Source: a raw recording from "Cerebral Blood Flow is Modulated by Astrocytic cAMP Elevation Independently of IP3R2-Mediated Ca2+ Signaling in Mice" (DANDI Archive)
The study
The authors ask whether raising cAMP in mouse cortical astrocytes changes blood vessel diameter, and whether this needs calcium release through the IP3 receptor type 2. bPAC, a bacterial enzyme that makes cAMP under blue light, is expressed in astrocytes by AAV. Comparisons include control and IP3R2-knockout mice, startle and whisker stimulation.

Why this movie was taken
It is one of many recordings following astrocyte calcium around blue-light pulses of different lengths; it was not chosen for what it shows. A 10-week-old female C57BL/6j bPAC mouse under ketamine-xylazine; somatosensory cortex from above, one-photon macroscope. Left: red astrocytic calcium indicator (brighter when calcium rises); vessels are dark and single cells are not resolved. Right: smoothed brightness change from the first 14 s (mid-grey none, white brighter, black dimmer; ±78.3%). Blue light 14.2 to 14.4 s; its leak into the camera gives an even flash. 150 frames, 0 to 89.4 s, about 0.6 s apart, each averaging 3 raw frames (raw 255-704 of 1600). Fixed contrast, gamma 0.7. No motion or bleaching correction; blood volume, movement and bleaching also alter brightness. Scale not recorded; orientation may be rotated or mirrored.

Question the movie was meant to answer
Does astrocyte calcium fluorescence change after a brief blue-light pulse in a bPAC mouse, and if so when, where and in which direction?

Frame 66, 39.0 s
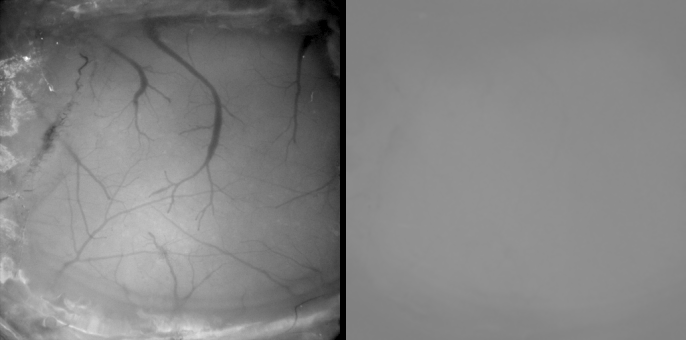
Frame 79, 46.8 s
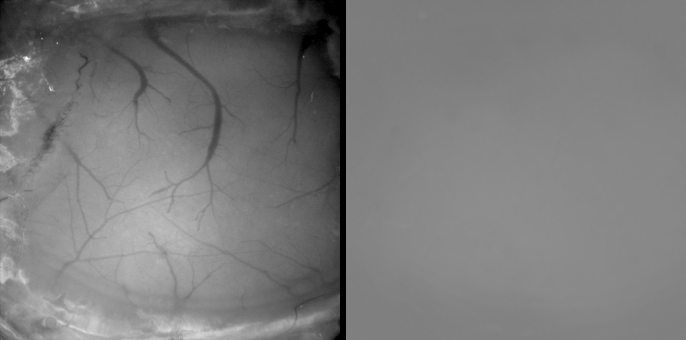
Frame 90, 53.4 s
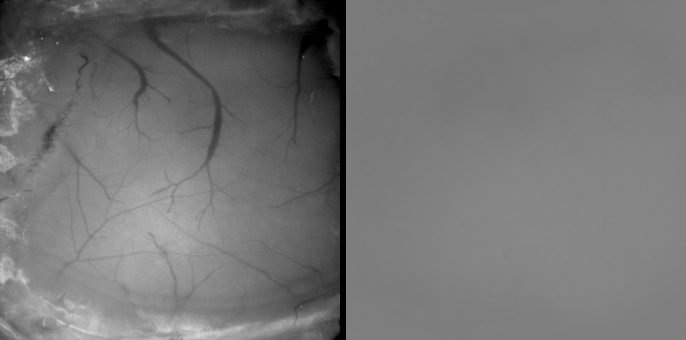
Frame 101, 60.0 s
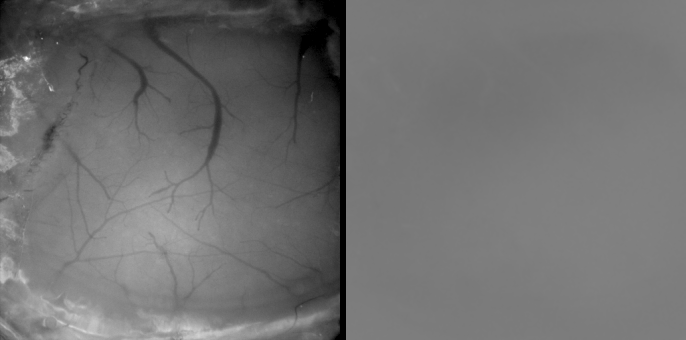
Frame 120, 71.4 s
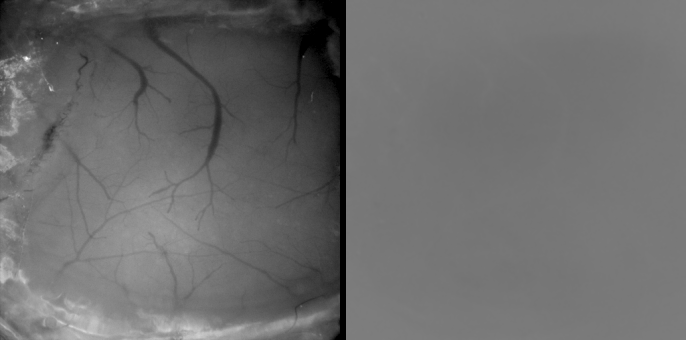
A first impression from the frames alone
Slow dimming crosses the cortex tens of seconds after the synchronous surge. Seen: regions recover in proportion until about 39 s, then the small-vein flank falls first. The signal passes 3% below baseline at about 50 s there, 62-65 s in central cortex and 68 s on the far flank, with no sharp front. Established: haemoglobin absorbs light, and many red indicators are pH-sensitive. Inference: this is a second process, separate from the parallel calcium rise. Candidates are a microvascular blood gain recruited region by region, astrocytes falling to or below resting calcium in turn, or a metabolic change such as cAMP-driven glycogen breakdown and acidification dimming the indicator. The summary reports a similar order in two other bPAC mice and only a drift in one control, which makes a link to bPAC plausible. A fixed tissue gradient or slow anaesthetic change is still possible.

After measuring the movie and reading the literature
Light-evoked astrocyte signal fades in spatial sequence
In three of three mice given a 0.2 s flash, the red astrocyte calcium signal rose almost everywhere within about a second but then faded region by region over 10 to 18 s, starting from the top of the picture; why it fades in this order, for example uneven light or a true regional difference, is not settled.

What could not be tested comes first. There is no map of cAMP, bPAC, blue light, blood or pH, only one control and one recording per mouse and pulse. The sequence is seen; its cause is not shown.

In this bPAC mouse a brief blue flash raises the red astrocyte signal almost at once, but recovery is uneven. From about 39 s the upper-left flank falls ahead and a broad oblique boundary moves to the lower right, passing -3% at 50, 62 and 68 s in three patches of the unsmoothed panel. The first reader's times are right. Averaging over 0.6 s and display smoothing cannot make this. It survives subtraction of the control's drift.

Top-first fading appears in 3 of 3 bPAC mice at 200 ms and 0 of 1 control. Agreement is partial: timing rises with y in all three, but x reverses in one, and two of the three map pairs correlate only at 0.34 and 0.55. Recovery is proportional until 36-39 s only in the main mouse. The order is weak at 1 s and absent at 3 s. Two fixed components carry 99.4% of late variance, so a standing mixture of decays can look like travel. Much of the below-baseline level is bleaching: 4.2% in the control against 6-9%.

My reading is a staggered end of one calcium elevation, perhaps 65% likely; that uneven light, expression or cAMP clearance sets the order is about 45%. Raw pulse leak correlates with fade time (0.89, 0.47, 0.78), and a longer pulse delays the fall to +3% in 2 of 2 same-mouse pairs. Several results speak against it. Fractional leak fails in most movies and reverses at 3 s. Another mouse's leak predicts timing as well or better. Peak height does not predict it in main. Position adds explanatory power in 4 of 4 movies. The 3 s response falls to +10% earlier than the 0.2 s one. Dose therefore cannot be separated from anatomy or optics.

Blood volume stays a serious rival, since light-driven astrocyte cAMP is reported to raise hemodynamic signals (PMC12554215). Pooled vessel width stayed within about 1.2% from 38 s, but that measure was never shown to detect a dilation and cannot see capillaries. Acidification is untested.

The nearest paper opened, PMC10487464, reports about 30 s of Gq-evoked astrocyte calcium; what is left as new is the staggered end under a light-driven cyclase. The source paper, PMC12260423, was not readable. Ten searches found no such report. The finding is real but modest, and may map the light path.

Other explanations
1. Intrinsic regional order of calcium or cAMP termination, independent of light (about 20%). For: top-first in 3 of 3 mice at 200 ms; position explains timing beyond amplitude and leak; amplitude-independent in main. Against: weak at 1 s and lost at 3 s; the x direction differs in 1 of 3 mice. Anatomical directions are not recorded.
2. Regional blood-volume gain (about 20%, alone or as a contribution). For: hemodynamic increases after light-driven astrocyte cAMP are reported (PMC12554215); blood dims macroscopic fluorescence (PMC13408869); main diverges only from about 36-39 s. Against, weakly: pooled pial width stayed within about 1.2% from 38 s on, and vessel contrast follows brightness. This is not a counted negative: the width measure was not shown to detect a known dilation, pools arteries with veins and cannot see capillaries. Width did change earlier (-4% in 16130118 lower vessels at 20 s, when glare is strong), and in the 1 s movie upper contrast fell to 0.943 at -4.6% brightness, lower than the other movies at that level.
3. Acidification or metabolic quenching of the red protein (about 8%). Untested.
4. Bleaching, focus drift or movement as cause of the order (about 5%). Bleaching explains much of the level (control -4.2%); the order survives a uniform correction and runs opposite to end-level differences. Focus was not tested by region.
5. Blue-light photoconversion of the indicator (about 1%). The light-stimulated control is back at -1.1% one frame after the leak, if it carries the same indicator.
6. Spreading depolarisation or slow anaesthetic wave (about 1%). No leading brightening edge seen; the one anaesthetised control has no sequence. No electrical recording.

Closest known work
Nearest opened: PMC10487464 (Ozawa et al. 2023, shares authors with the source paper; checks, passages). Same: blue LED through thinned skull over somatosensory cortex under a macroscope, about 30 s astrocyte calcium elevation. Differs: Gq receptor instead of a cyclase, macroscopic imaging of vessels. What is left as new: the end of a cAMP-linked elevation is staggered across the cortex, top-first in 3 of 3 mice.
PMC12260423 (source paper): tried, not readable.
PMC12554215, opened in passages. Same: light-driven cAMP in cortical astrocytes, hemodynamic increases. Differs: red-light cyclase; no regional calcium timing in passages read.
PMC13408869, opened in passages. Same: wide-field dimming with blood volume and anterior-to-posterior order. Differs: natural sleep, about 1 s lag, not evoked.
PMC12462443, opened in passages: neuronal, astrocytic and hemodynamic imaging of sensory responses; no staggered fading in passages read.
PMC8019746, opened in passages: light-evoked transient astrocyte calcium; no regional offset in passages read.
PMC13355343, opened in passages: calcium-cAMP crosstalk in olfactory bulb; no spatial sequence in passages read.
PMC5544736, abstract only: red cAMP sensor usable with PACs.

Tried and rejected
Steepest fall as a front marker: dominated by a fall shared by all regions at 39-40 s in main. Rise time as predictor: undefined in most main pixels because the rise is clipped and fast; -0.71, -0.51 and -0.58 in 16130118, 16129995 and the 1 s movie. Peak amplitude as sole cause: 0.05 in main. Fractional leak as dose map: fails in 16130118, 1 s and 3 s. Image movement: no shift found, estimator not validated. Vessel dilation: not detected but detection not validated. Bleaching as cause of the order: survives uniform subtraction. Normalised timing at 3 s: slow oscillations make the crossing jump. Ten literature searches found no report of the sequence.

